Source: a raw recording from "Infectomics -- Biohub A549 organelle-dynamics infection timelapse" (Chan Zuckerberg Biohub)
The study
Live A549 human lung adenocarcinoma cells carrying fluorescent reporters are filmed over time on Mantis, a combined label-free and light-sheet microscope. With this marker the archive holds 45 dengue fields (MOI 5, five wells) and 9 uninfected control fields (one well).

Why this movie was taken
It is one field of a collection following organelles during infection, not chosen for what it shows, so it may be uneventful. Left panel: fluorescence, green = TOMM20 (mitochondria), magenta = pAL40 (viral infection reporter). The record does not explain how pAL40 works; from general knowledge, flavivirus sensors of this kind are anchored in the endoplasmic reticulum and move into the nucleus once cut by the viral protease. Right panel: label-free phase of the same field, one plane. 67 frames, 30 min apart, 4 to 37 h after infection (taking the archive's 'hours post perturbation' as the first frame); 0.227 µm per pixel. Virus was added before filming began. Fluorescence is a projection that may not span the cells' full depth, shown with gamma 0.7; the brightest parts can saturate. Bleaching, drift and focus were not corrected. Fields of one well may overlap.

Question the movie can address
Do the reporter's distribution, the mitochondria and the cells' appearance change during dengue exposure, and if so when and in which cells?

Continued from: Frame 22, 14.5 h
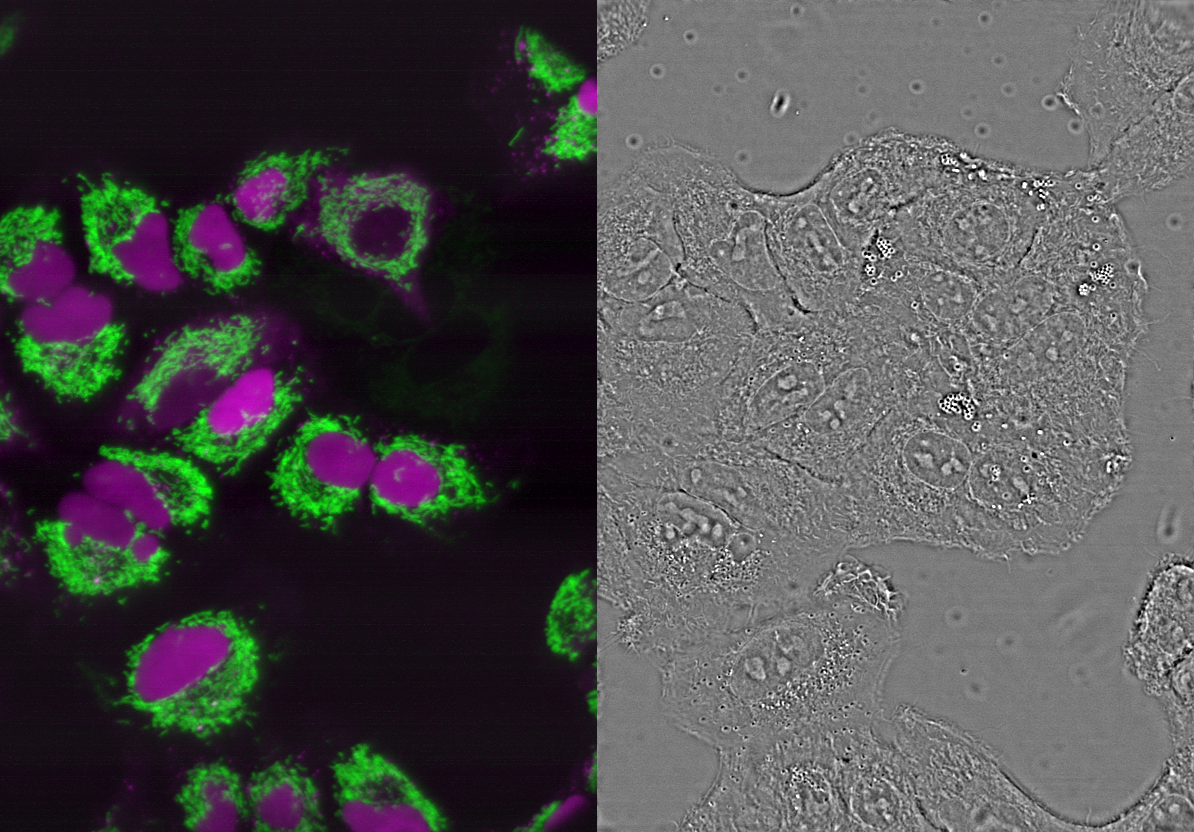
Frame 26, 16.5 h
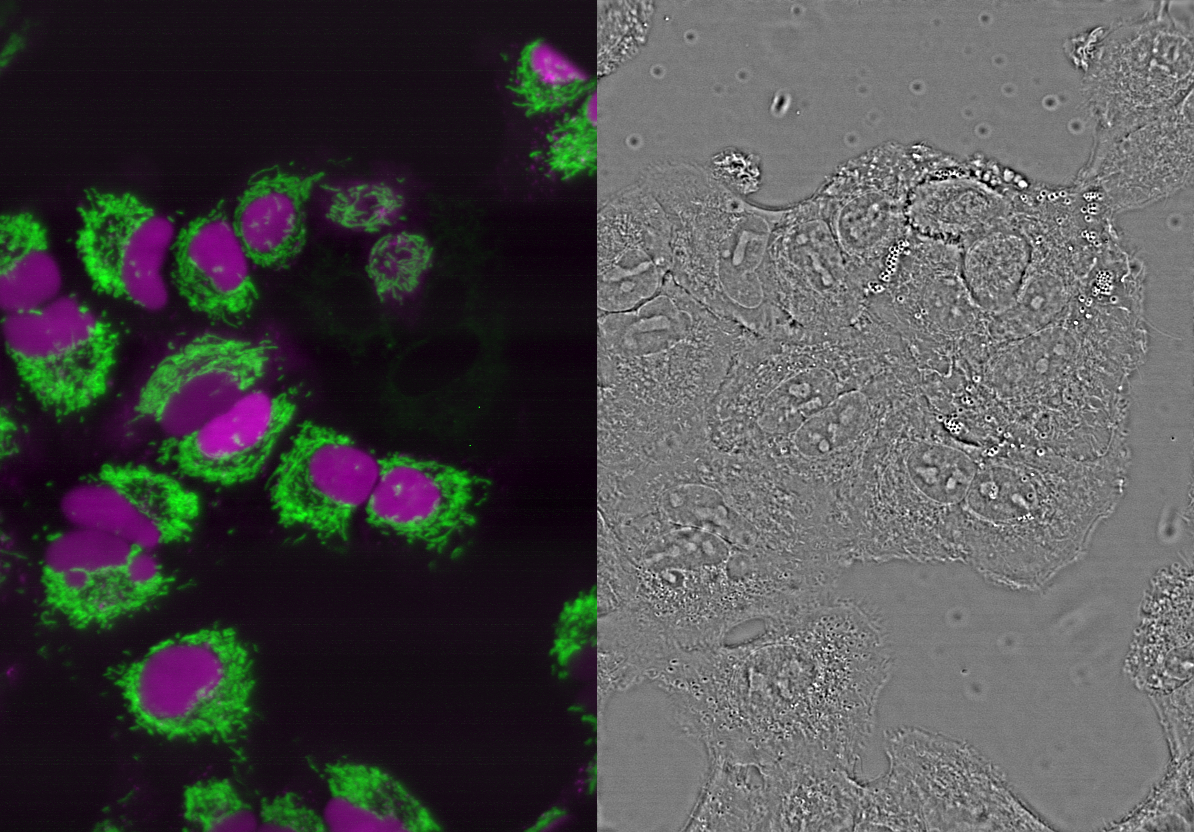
The uppermost island cell, the one with the dim nucleus, now divides rapidly. It is still flat at 15.5 h, a sphere with short retraction fibres and a ring of mitochondrial pieces at 16 h, and two compact daughters by 16.5 h. The dark centre of that ring is probably where the chromosomes exclude organelles. Neither daughter yet shows a pAL40-filled nucleus, but they have barely begun to flatten, so whether they carry active protease remains open. A cell at the upper right edge also rounds by 15.5 to 16 h and respreads with a strongly pAL40-filled nucleus, consistent with division although its sister is not visible.

The middle pair's upper cell, the other late one, now turns: its nucleus passes its cytoplasm from about 15.5 h and is nearly twice as bright by 16.5 h, about six hours behind its lower neighbour, so a cell that stays dark for long can still become positive.

In the upper droplet-filled cell, mitochondria curl around the pAL40-filled side bodies. The lowest droplet-filled cell folds down its ruffle and closes against the island, leaving a small oval gap. Elsewhere mitochondria stay thread-like, and no cell shows evident damage.

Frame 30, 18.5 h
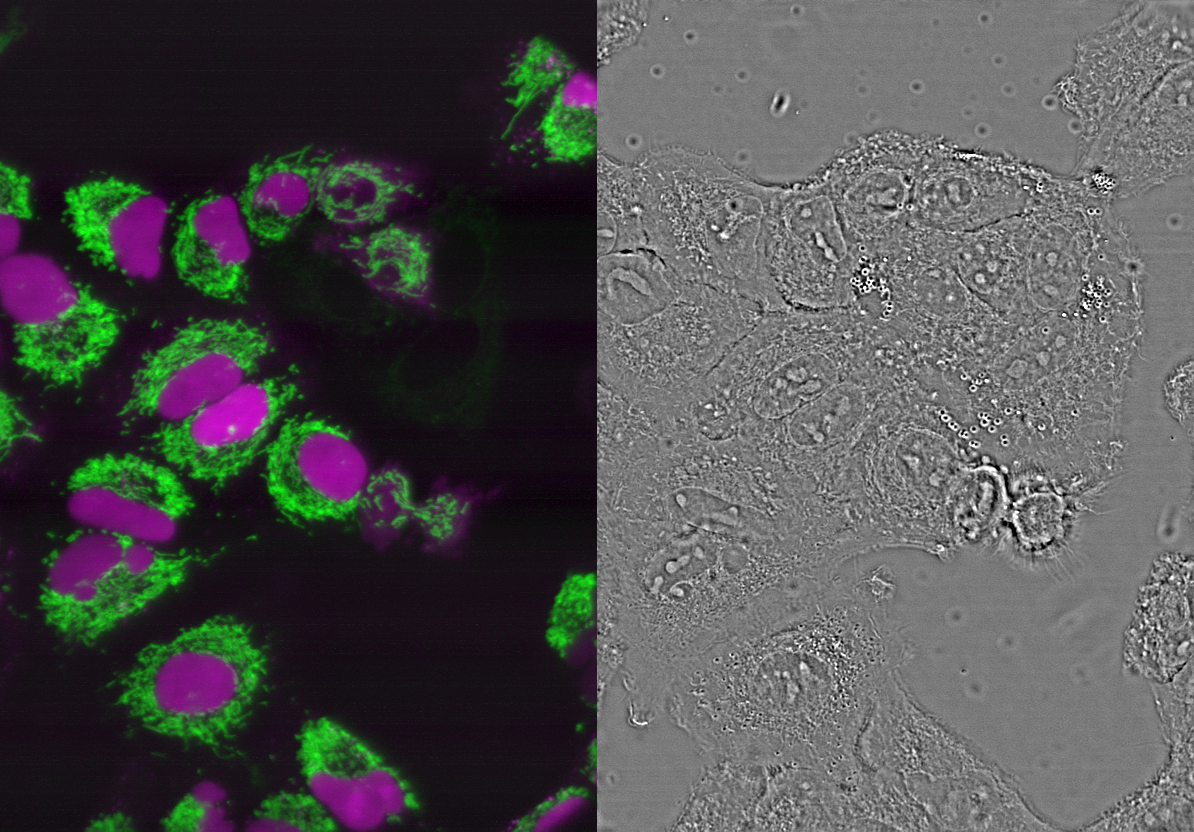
Another protease-positive cell divides, and its pAL40 behaves as a freely diffusing nuclear protein would. The right-hand cell of the pair at the lower island edge keeps a filled nucleus through 17.5 h; at 18 h it is round, its reporter is dimmer and spread through the cell, and its mitochondria are scattered pieces. The nuclear envelope has probably opened and released cleaved reporter. By 18.5 h two daughters cling by retraction fibres, mitochondria still running through the narrow bridge between them. Neither has refilled a nucleus.

The uppermost cell's daughters differ. They flatten from 17 h, with nuclei and nucleoli visible in phase and mitochondria extending around them, yet pAL40 remains cytoplasmic at 18.5 h. Earlier daughters refilled about an hour after division was seen, so this lineage probably has little active protease, although low reporter expression could hide some.

The middle pair's upper nucleus fills fast, nearly doubling in two hours to about four times its fading cytoplasm, so cutting there is well under way. The lowest droplet-filled cell draws back from the island, reopening the gap. Mitochondria elsewhere remain thread-like, without obvious damage.

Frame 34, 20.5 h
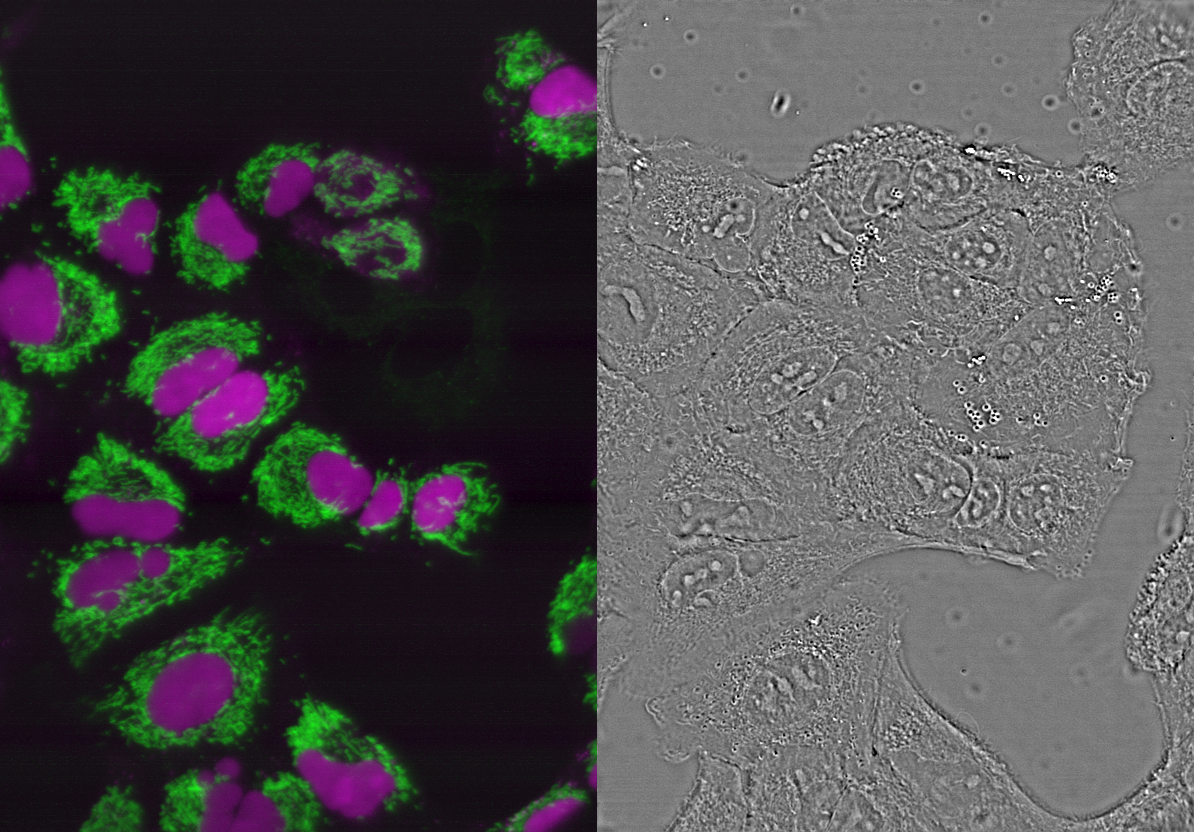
Cleaved pAL40 returns to the new daughter nuclei quickly, within half an hour of their re-forming. The lower-edge daughters, still joined at 18.5 h, have compact, filled nuclei by 19 h and have flattened in phase. Such speed favours re-import of reporter cut before mitosis over a fresh round of cleavage. The outer daughter then spreads to the free edge and extends thread-like mitochondria, while its sister stays narrow, wedged between neighbours.

The uppermost cell's daughters remain the counterexample: about four hours after division, their nuclei are still dark within mitochondrial rings and faint cytoplasmic pAL40. A delay in nuclear re-import no longer explains this, so little active protease is likelier.

The reporter-positive cell at the island's upper left, whose nucleus was already crescent-shaped in earlier frames, keeps it indented and lobed, with mitochondria massed against one side. Virus-remodelled membranes could be pressing on it, but crowding or cytoskeletal forces could do the same. Mitochondria remain thread-like and cells attached.

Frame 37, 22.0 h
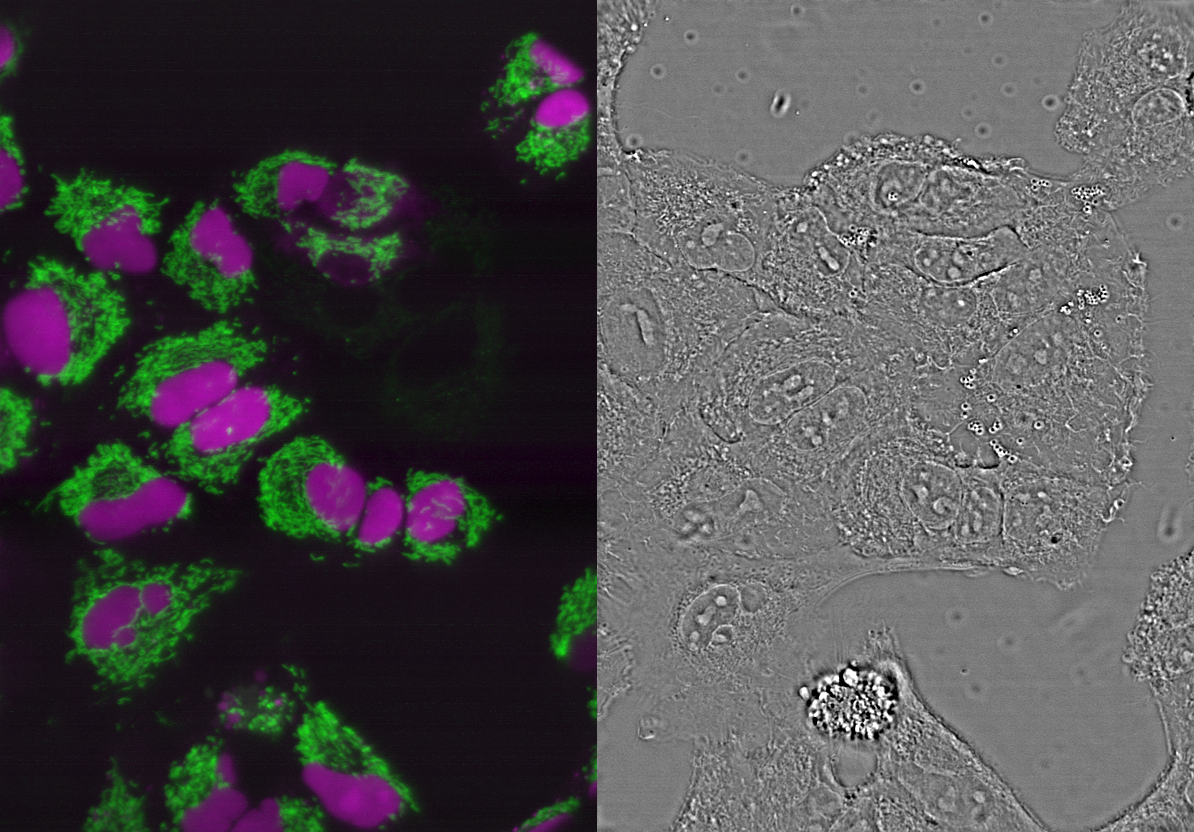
Death now appears in this field, and it takes one of the first two cells to show protease. The lowest droplet-filled cell, its nucleus filled since 8.5 h, collapses, most likely by apoptosis, about 13 h after nuclear pAL40 began to rise. Flat and thread-rich at 20.5 h, it is contracted and heavily blebbed by 21 h, yet pAL40 still marks a large, slightly indented nucleus, which argues against mitotic rounding. By 21.5 h it has shrunk to a cluster of blebs, with scattered mitochondrial pieces and reporter in small separate bodies, consistent with nuclear fragmentation or leakage into blebs. Mitochondria were not obviously abnormal beforehand, so their breakup looks like part of dying. Viral stress is plausible, but the upper droplet-filled cell, positive for just as long, stays spread and healthy-looking, and background death cannot be excluded.

At the upper right edge, a bright-nucleus cell rounds and loses its nuclear concentration at 21 h, then has a filled nucleus again by 22 h beside a neighbour that was already positive. This suggests mitosis and re-import, though no sister can be told apart. The uppermost cell's daughters still lack clearly filled nuclei.

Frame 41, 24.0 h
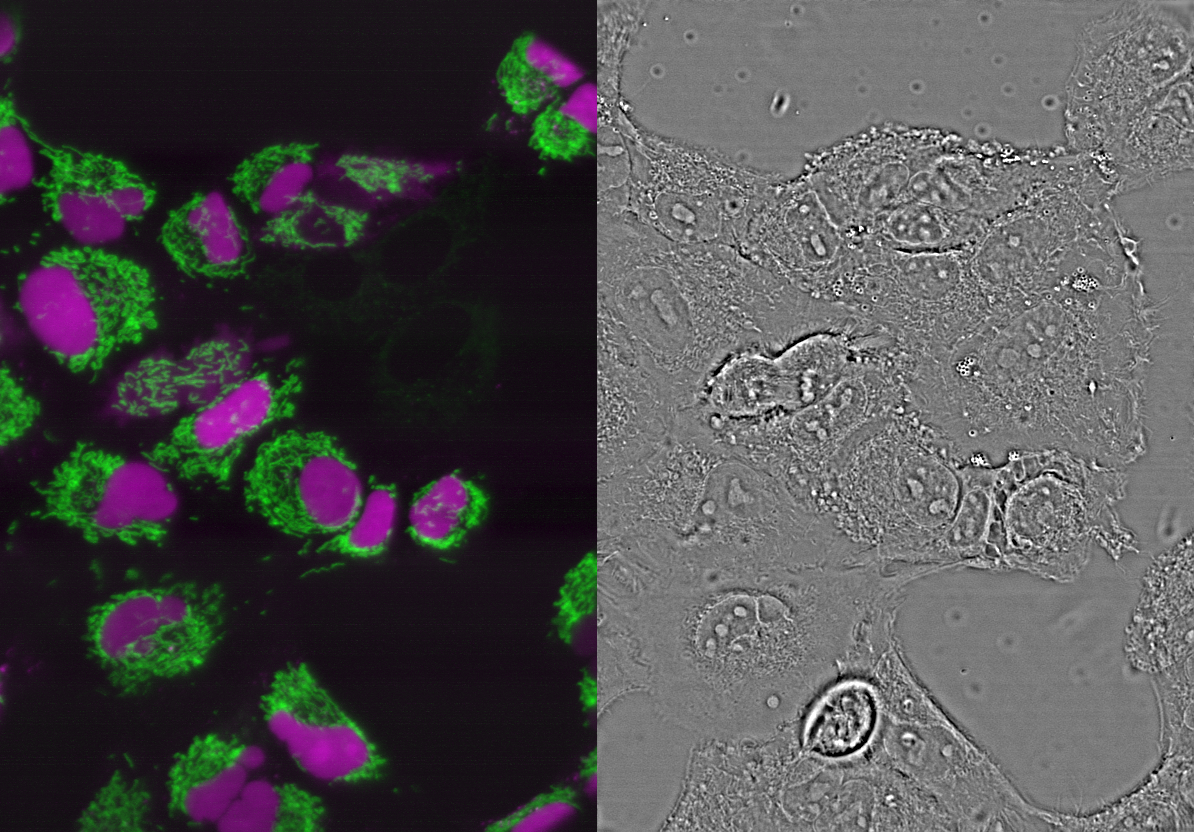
The upper cell of the middle pair divides while its neighbour stays in interphase, which shows that these are two separate cells rather than one binucleate cell, whose nuclei would normally enter mitosis together. Its nucleus is filled at 23 h; by 23.5 h pAL40 has dispersed through the cell and mitochondria are scattered short rods. By 24 h a furrow pinches it into two lobes, probably late anaphase or telophase, so high protease reporter signal has still not blocked division.

The dying cell loses its blebs and becomes a smooth, refractile sphere by 23.5 h, while both markers fade almost completely by 24 h. Secondary necrosis, with membrane failure and protein breakdown, is likely, though lifting out of the imaged depth could contribute.

The outer lower-edge daughter contracts from its sister, opening a gap, but keeps a filled nucleus. The uppermost cell's daughters remain dark-nucleated over seven hours after division. In the large left-hand cell, some mitochondria look thicker and ring-like, perhaps early stress.

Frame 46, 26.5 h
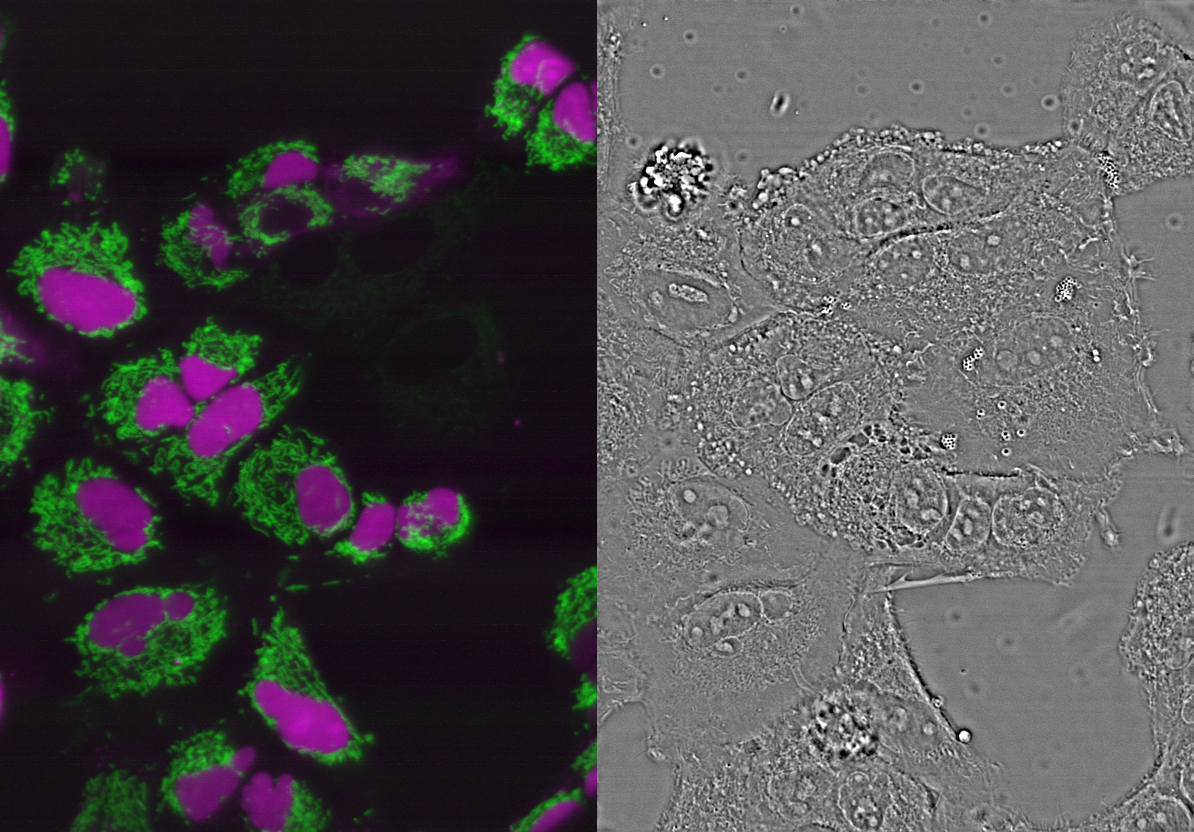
A second protease-positive cell dies, and faster than the first. The cell at the island's upper left, with the lobed nucleus, is still spread at 25.5 h with dense mitochondria and a filled nucleus. By 26 h it is a heavily blebbed ball with only traces of TOMM20 and pAL40. Blebbing suggests apoptosis, perhaps already leaking protein, although rounding up out of the imaged depth could exaggerate the fading. Two deaths strengthen the case for viral cytotoxicity without proving it. The first dead cell breaks down to granular remains by 26.5 h.

The dividing middle cell finishes cytokinesis by 24.5 h, and both daughters already have filled nuclei, again favouring re-import of cleaved reporter. The larger cell at the lower island edge abruptly gains clustered vacuole-like bodies beside its nucleus from 26 h, possibly swollen endosomes, macropinosomes or dilated ER, while its mitochondria stay thread-like. The uppermost cell's daughters still lack filled nuclei ten hours after division.

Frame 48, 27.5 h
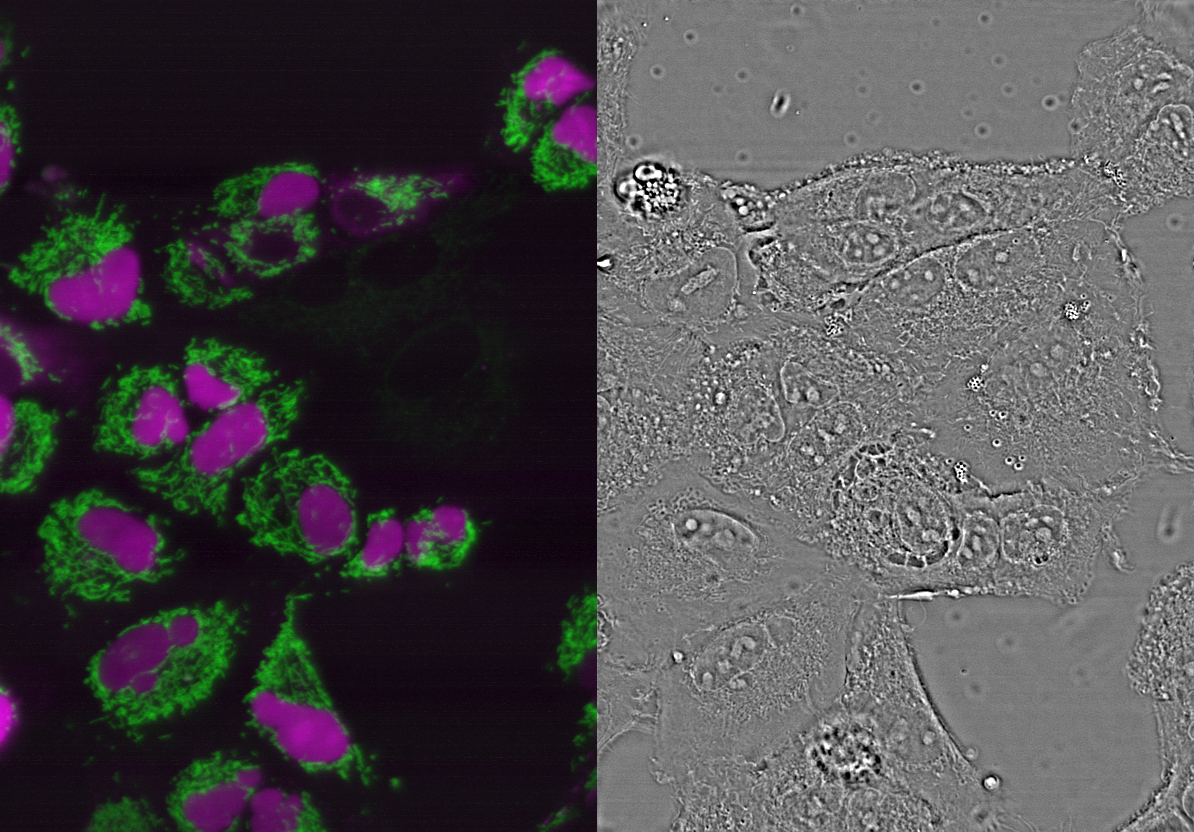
Vacuolation advances in the larger cell at the lower island edge without yet killing it. The clustered bodies that lay beside its nucleus surround much of it by 27 h and persist at 27.5 h, yet pAL40 still fills an intact nucleus and mitochondria remain long threads, displaced around the crowded region. Swollen endosomes or dilated ER both remain possible; dengue-driven membrane stress is plausible but unproven.

At the left end of the upper-edge group, a small reporter-positive cell dims and narrows its nuclear pAL40 over the hour, and a gap opens at the nearby cell border by 27.5 h. This may be early rounding or injury, although overlying mitochondria could mask the nucleus.

The uppermost cell's daughters still exclude reporter from their nuclei, and the right one now shows a dark nucleus rimmed by cytoplasmic pAL40, strengthening the case for little protease. The second dead cell shrinks to refractile debris and loses its remaining TOMM20. Most other reporter-positive cells stay attached, their mitochondria unfragmented.

